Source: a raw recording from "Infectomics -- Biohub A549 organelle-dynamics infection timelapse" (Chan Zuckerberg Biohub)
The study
Live A549 human lung adenocarcinoma cells carrying fluorescent reporters are filmed in 3D on Mantis, a combined label-free and light-sheet microscope, to follow organelles over time with and without virus. With this marker there are 45 fields with Zika virus (MOI 5, five wells) and 9 uninfected control fields (one well).

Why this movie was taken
It is one of the Zika virus (MOI 5) fields, recorded as part of the collection and not chosen for what it shows. Left: light-sheet fluorescence, green = SEC61B (endoplasmic reticulum), magenta = pAL17 (viral infection reporter). From general knowledge, not the record, such sensors are anchored in the ER and move into the nucleus once cut by the viral protease. Right: label-free phase (oblique illumination) of the same field, one plane. 57 frames, 30 min apart, from 5 h to 33 h after infection (taking the archive's 'hours post perturbation' as the first frame); 9 frames are empty and shown black. 0.260 µm per pixel. Fluorescence is a projection that may miss part of the cell depth, with gamma 0.7 and fixed contrast; the brightest parts can saturate. Bleaching, drift and focus are uncorrected. Fields of one well may overlap.

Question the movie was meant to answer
Do the ER marker, the infection reporter and the cells' shape change over this period after Zika virus is added and, if so, when and in which cells?

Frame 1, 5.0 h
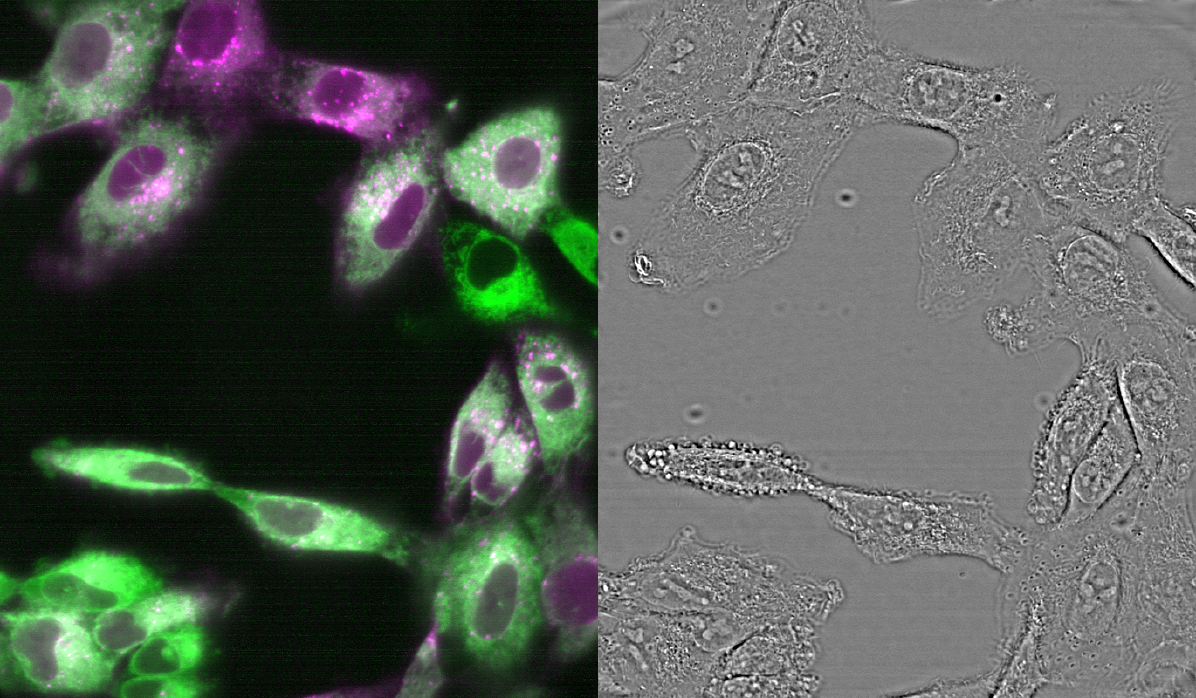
These A549 cells carry a tagged SEC61B, a subunit of the translocon through which new proteins enter the ER, so the marker traces ER membrane and the nuclear envelope continuous with it. Zika virus depends on this organelle: in other work, its RNA is translated there into a polyprotein, cut partly by the viral NS2B-NS3 protease, and copied in pockets of remodelled ER membrane. pAL17 presumably tests for that protease by moving from ER to nucleus when cleaved, so the movie asks which cells become infected, when, and how their ER and shape respond.

At 5 h the ER looks largely intact: SEC61B fills the cytoplasm, rims nuclei and shows no obvious large ER clearing or collapse. Most cells are spread and attached, with clear nuclei and nucleoli; two slender cells touch end to end through a narrow neck, perhaps recent sisters, and one has a beaded, blebby edge. Expression varies widely, from cells with almost only SEC61B and a dark nucleus to cells dominated by pAL17. pAL17 also marks perinuclear puncta and several nuclei. This early, the nuclear signal may be baseline leakage or, in projection, overlying cytoplasm, so it cannot yet be read as infection; each cell's later change will be more informative.

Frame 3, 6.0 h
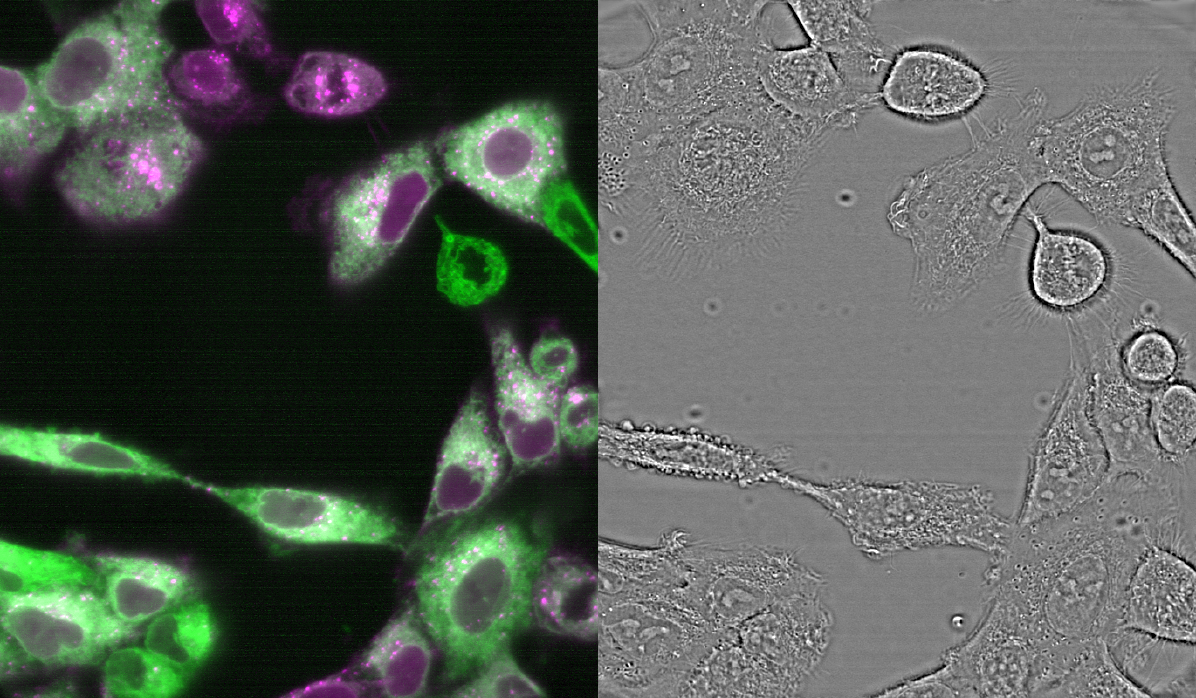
Several cells pass through mitosis in this hour, so division, not infection, explains the largest shape changes. One cell on the right rounds by 5.5 h, its nuclear outline gone, and by 6.0 h two small round cells, almost certainly its daughters, lie in its place. A pAL17-rich cell at the upper edge rounds and is likewise replaced by a pair. By 6.0 h the SEC61B-only cell has rounded on retraction fibres, its ER reorganised around a ragged dark centre, probably the spindle and chromosomes. A pAL17-rich neighbour is also rounded, with puncta on both sides of a central band suggesting a metaphase plate. The large upper-left cell has lost its nuclear outline, probably entering mitosis.

Such breakdown would mix nuclear and cytoplasmic pAL17, so changes across division cannot report protease activity. In interphase cells, nuclear pAL17 stays sharply bounded without a clear rise, favouring a real baseline pool. The slender pair draws apart as its neck thins to a thread, supporting late separation of sisters.

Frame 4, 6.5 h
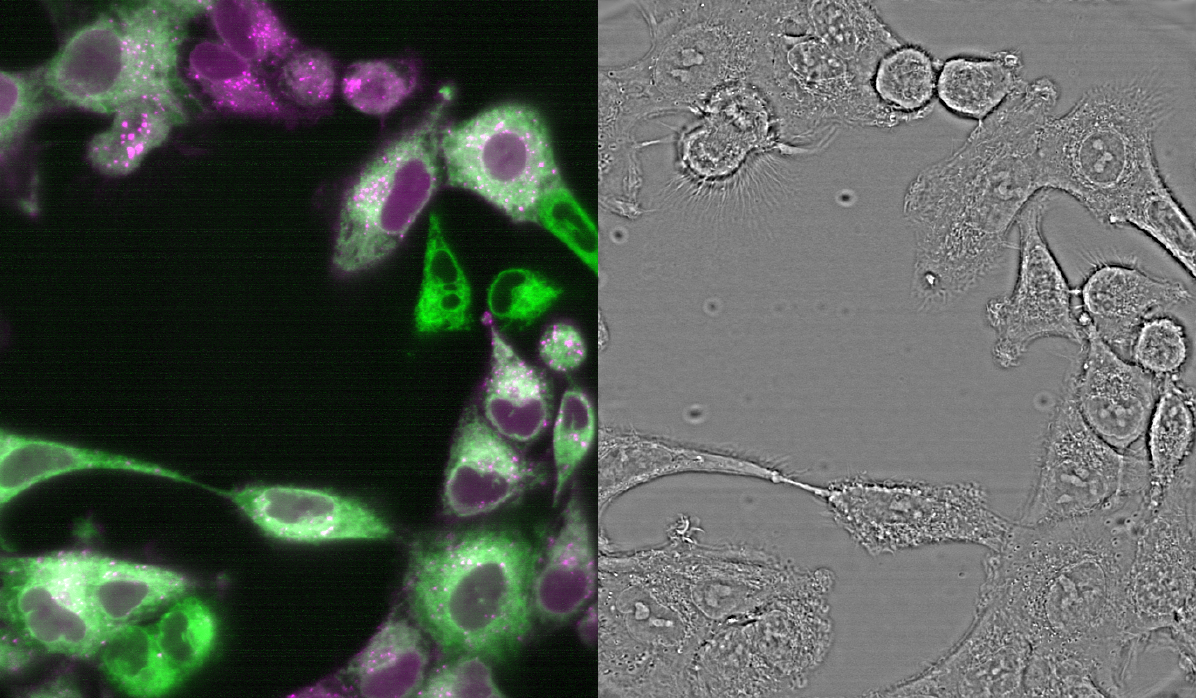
The cells that entered mitosis earlier are now dividing or leaving it, confirming the earlier readings. The SEC61B-only cell has become two daughters, already flattening, with SEC61B rims around SEC61B-poor interiors; ER membrane has probably rewrapped the chromatin to rebuild the nuclear envelope. One daughter shows two dark compartments, perhaps a lobed or fragmented nucleus, though a vacuole is possible. The pAL17-rich cell with the central band is now two round cells side by side, each inheriting puncta. The large upper-left cell has pulled in, leaving retraction fibres, and looks two-lobed in phase, probably in anaphase or early cytokinesis.

Of the small pair on the right, one daughter has elongated with a clear nucleus while its likely sister stays round. The slender sisters remain tethered by a thin thread with a bead, possibly a midbody.

Interphase cells show no clear rise in nuclear pAL17 and no gross ER rearrangement, so infection is still not evident.

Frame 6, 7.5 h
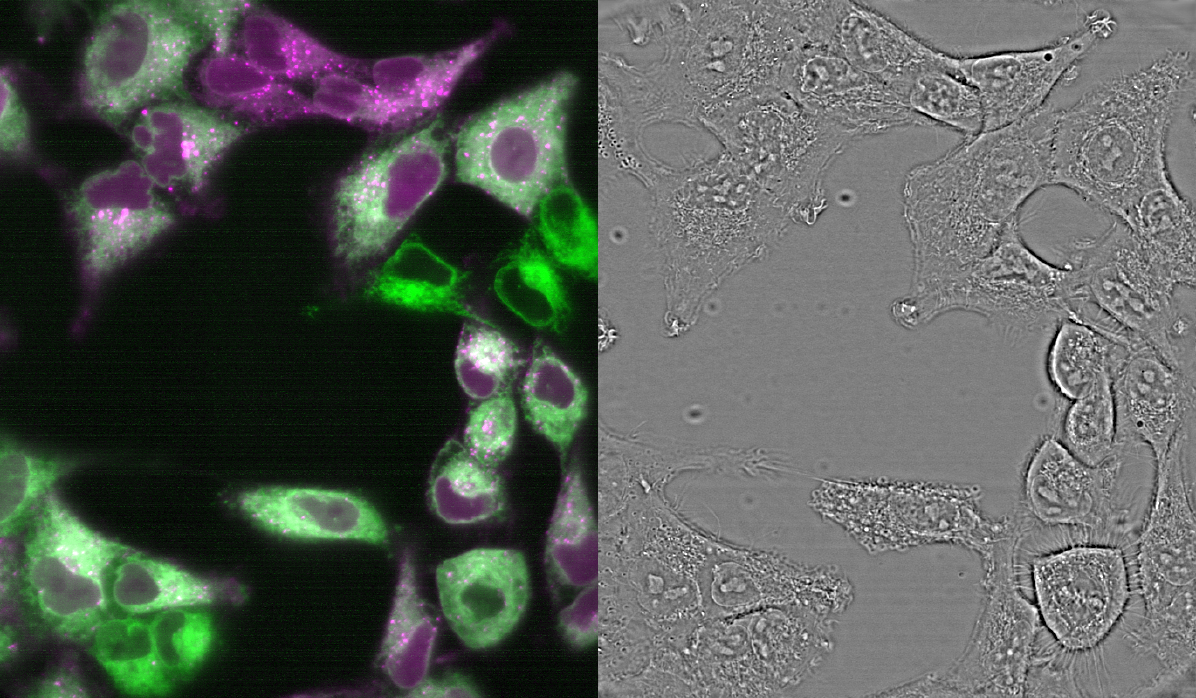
Division still dominates, and daughters are rebuilding their interphase organisation. The large upper-left cell has divided, confirming the earlier mitotic reading. Its two daughters have spread, with sharply bounded nuclei holding pAL17 and bright puncta beside them. Refilling this soon after mitosis probably reflects import of an existing pool, so it is not evidence of viral protease. Both nuclei are lobed, one with small separate-looking pieces, suggesting imperfect nuclear reassembly or chromosome segregation.

The pAL17-rich pair at the upper edge has flattened and regained nuclei. The SEC61B-only daughters now have continuous envelope rims and ER massed beside the nucleus; the second compartment in one shrank and disappeared, so it may have been a lobe that merged or a transient vacuole.

The large lower-right cell, still spread at 7.0 h, has rounded on retraction fibres around a ragged SEC61B-poor centre, probably early mitosis. The slender sisters' tether is lost, consistent with abscission. Interphase nuclei show no clear pAL17 rise, so infection remains undetected.

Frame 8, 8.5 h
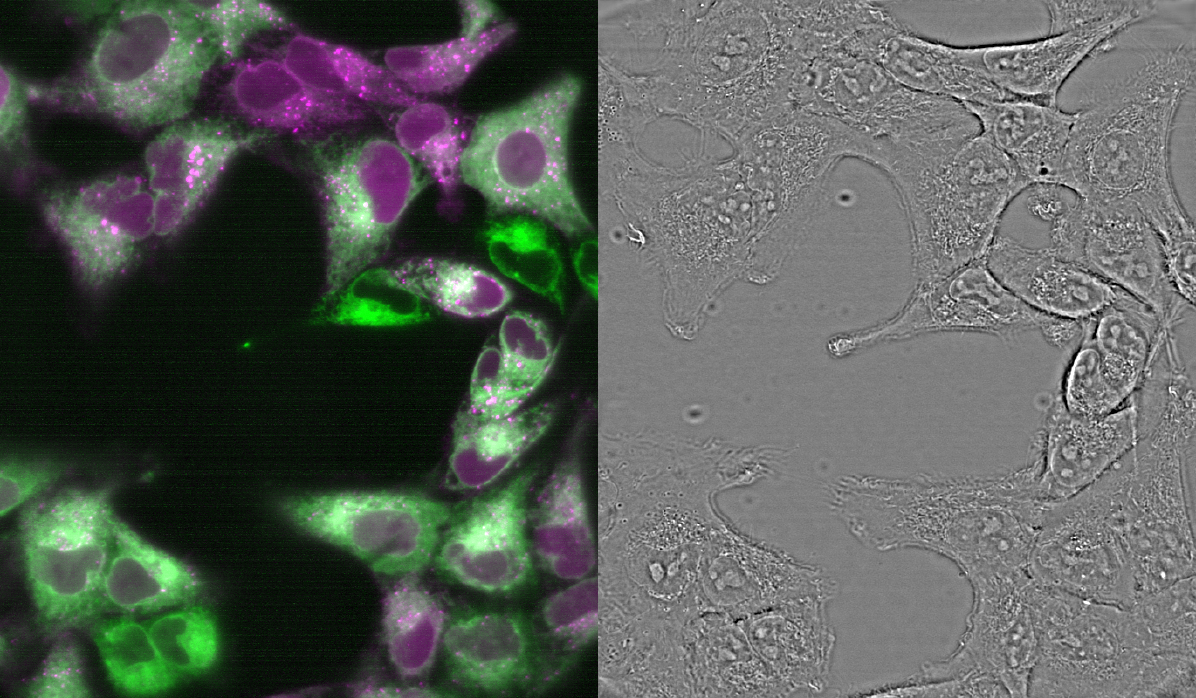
The large lower-right cell completes division, and its daughters spread quickly. By 8.0 h two cells with distinct nuclei have replaced it; by 8.5 h they have flattened and lost the retraction fibres, with SEC61B massed beside their nuclei. That speed suggests the cell was nearer metaphase than early mitosis at 7.5 h. Both nuclei again hold weak pAL17, as expected if the baseline pool returns when the envelope reseals.

Elsewhere migration and crowding dominate. One SEC61B-only daughter draws out a long process into open space, with a SEC61B-bearing bulb at its tip and little ER along the shaft. The slender lower cell broadens a thin leading edge. The small cells on the right pack together; two nuclear profiles in one apparent outline probably belong to overlapping neighbours, though binucleation cannot be excluded.

The upper-left daughters keep lobed nuclei, so their irregularity outlasts reassembly. Most interphase nuclei and ER show no clear infection-linked change. The one hint is the large central cell, which has not divided: its nuclear pAL17 has crept slightly above its cytoplasmic level.

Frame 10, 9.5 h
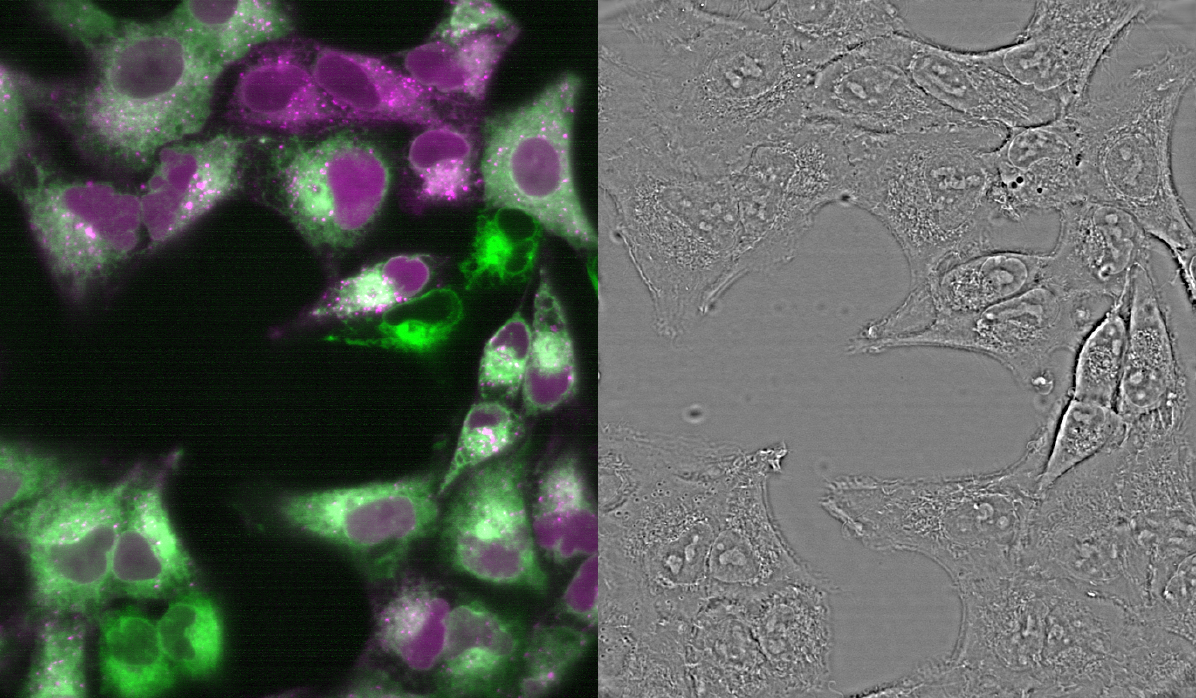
Cell movement and shape change dominate this hour, with one early candidate for an infection response. The large central cell's nuclear pAL17 has risen by about half since 6.5 h and now exceeds its cytoplasm, and SEC61B starts to cluster on one side of the nucleus. The cell has changed shape and has not divided, but its cytoplasmic signal has held steady, so release by viral protease is a reasonable guess. In other work, an ER-anchored protease reporter began entering nuclei about 8 h after dengue infection (PMC9640912).

The SEC61B-only daughter has given up most of its long process: the far bulb is gone, and a shorter, ER-containing extension remains, so the protrusion probably failed to hold its adhesion. The slender pAL17-positive neighbour has slid alongside it and now points a tapered process into the open space.

The small cells on the right resolve into three separate bodies, each with one nucleus, which supports overlapping neighbours over binucleation. One has rounded SEC61B-poor gaps in its narrow end, either vacuoles or gaps in a sparse ER network. The other SEC61B-only daughter's nucleus has two rimmed compartments, probably deep lobes seen in a new orientation.

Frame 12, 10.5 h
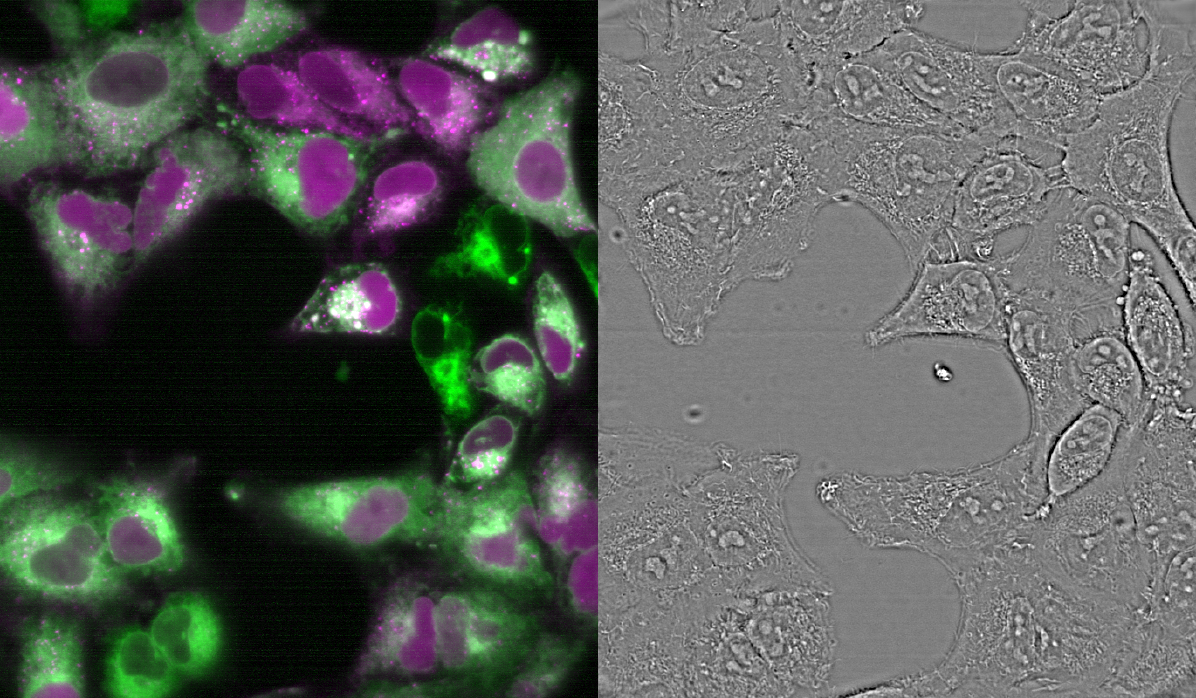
PAL17 is now moving toward the nucleus in several interphase cells, extending the pattern that fits viral protease activity beyond the central cell. Among the pAL17-rich cells at the upper edge, nuclei that were dimmer than or similar to the cytoplasm now stand out as cytoplasmic pAL17 weakens. The large central cell's nuclear signal stays strong, and one lower-left nucleus gains pAL17 by about a third while its neighbour changes less. Focus could alter brightness, but a nuclear gain with a cytoplasmic loss in the same cell is hard to explain that way.

The tapered pAL17-positive cell beside the open space changes most. SEC61B forms bright globules, first at its process and then around the nucleus, leaving a sparser peripheral ER, while nuclear pAL17 brightens. ER remodelling by virus is plausible, but ER stress or reporter aggregation could look similar. An upper-right cell carries similar globules.

The SEC61B-only daughter withdraws its remaining process and turns its ER toward the small cells. With no visible pAL17, its infection status cannot be read. The ER gaps in the small neighbour become inconspicuous, arguing against lasting vacuolation.

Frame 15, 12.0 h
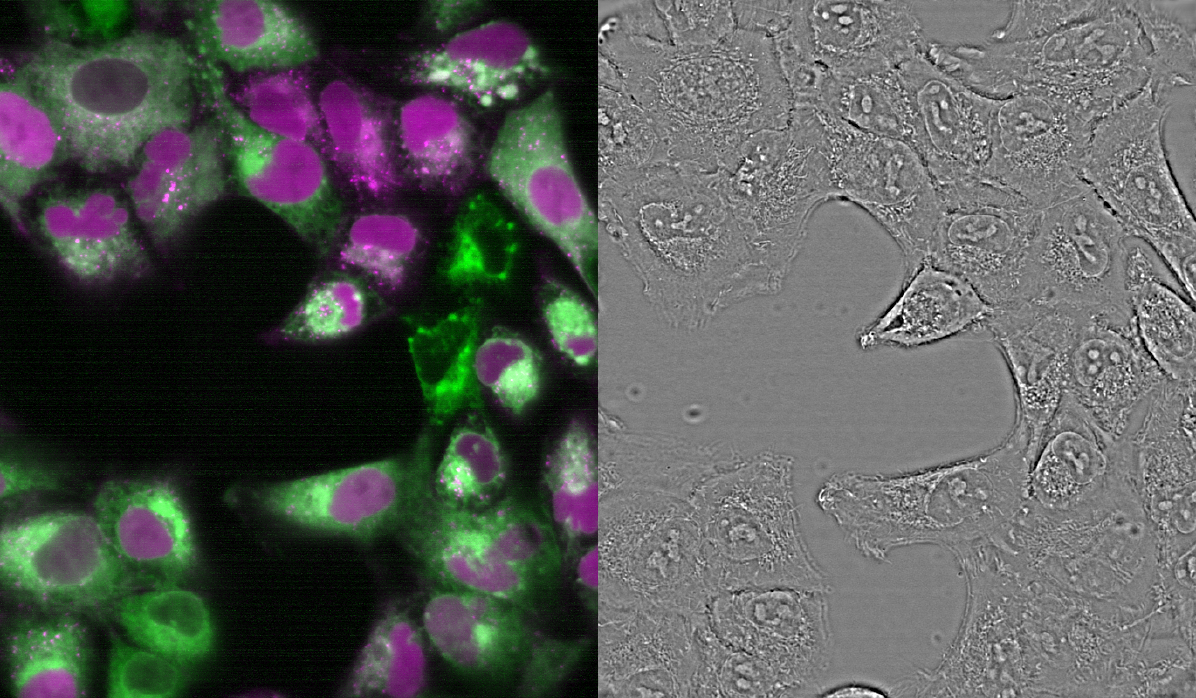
The infection reading strengthens, because nuclear pAL17 persists or rises in many non-dividing cells for another 1.5 h while ER reorganises in some of them. The large upper-right cell's nuclear signal climbs by about half as its cytoplasm fades, and the central and pAL17-rich upper cells keep bright nuclei over weaker, punctate cytoplasm, as expected if viral protease keeps releasing the reporter. Baseline drift does not explain it: in uninfected fields of this experiment nuclear pAL17 holds level or dims over these hours.

SEC61B gathers into dense masses beside nuclei. The central cell's nucleus becomes indented around one, and the tapered cell contracts as its nucleus narrows to a crescent against a ring-like mass. In other work, Zika concentrates small ER clusters into large perinuclear replication compartments (PMC10754076); contraction and crowding could contribute here. The small right-edge cell's ER expands as its nucleus shifts toward one end.

Both SEC61B-only daughters gain bright peripheral globules, suggesting that they too are affected; uninfected cells with strong SEC61B stay free of them, which argues against overexpression alone. The response is uneven: the large upper-left cell keeps a dim nucleus and spread ER, and the lower-left SEC61B-only pair shows no globules.

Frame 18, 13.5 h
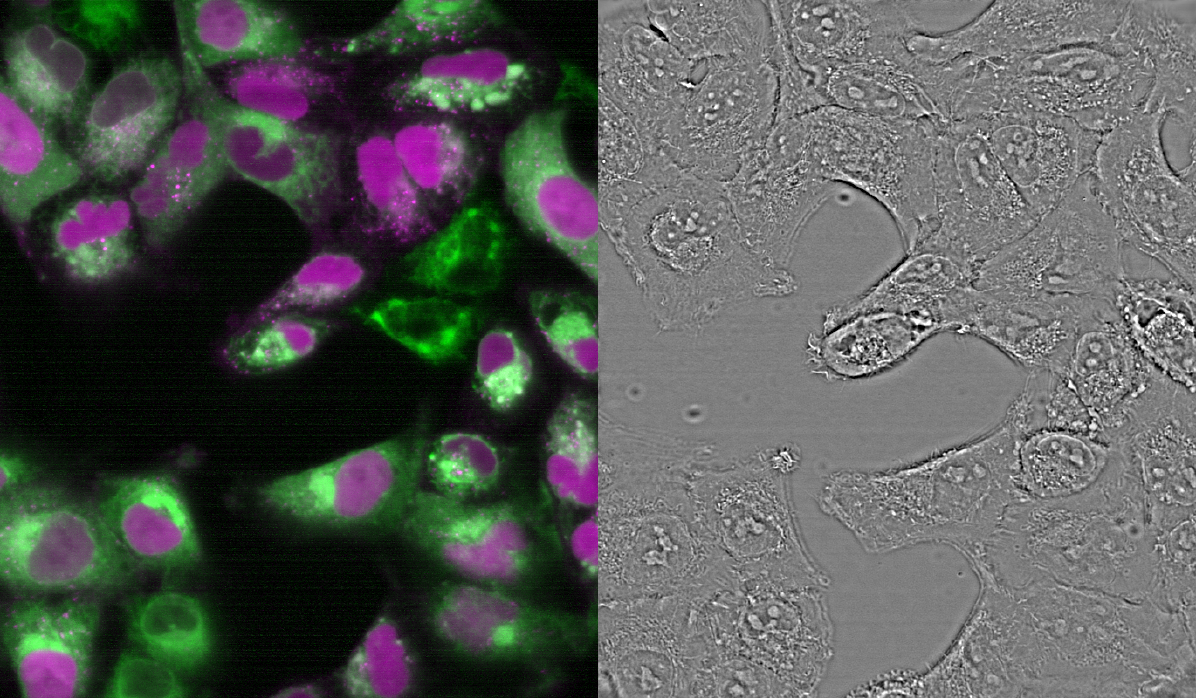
The infection-like response persists through this interval, but it remains uneven, and one weakly responding cell still divides. The large upper-left cell rounds on retraction fibres by 12.5 h, its ER excluded from a central gap, and two daughters replace it by 13.0 h. By 13.5 h they have spread, with dim pAL17 nuclei, one deeply notched. Mitosis has mixed its reporter, so these nuclei say little about protease.

Among non-dividing cells, the adjacent upper pair keeps very bright nuclei, and the lower tapered cell's nucleus brightens beside a compacting SEC61B mass. The central cell's nucleus folds more deeply around its ER mass, but its pAL17 dims by 13.5 h; reshaping or focus may contribute, so its earlier rise is not steadily sustained.

The globule-bearing cell beside the open space contracts and blebs, showing a transient SEC61B-poor cavity at 12.5 h, then partly respreads. This suggests reversible stress or contractility rather than completed death. The SEC61B-only daughters retain globules while broadening.

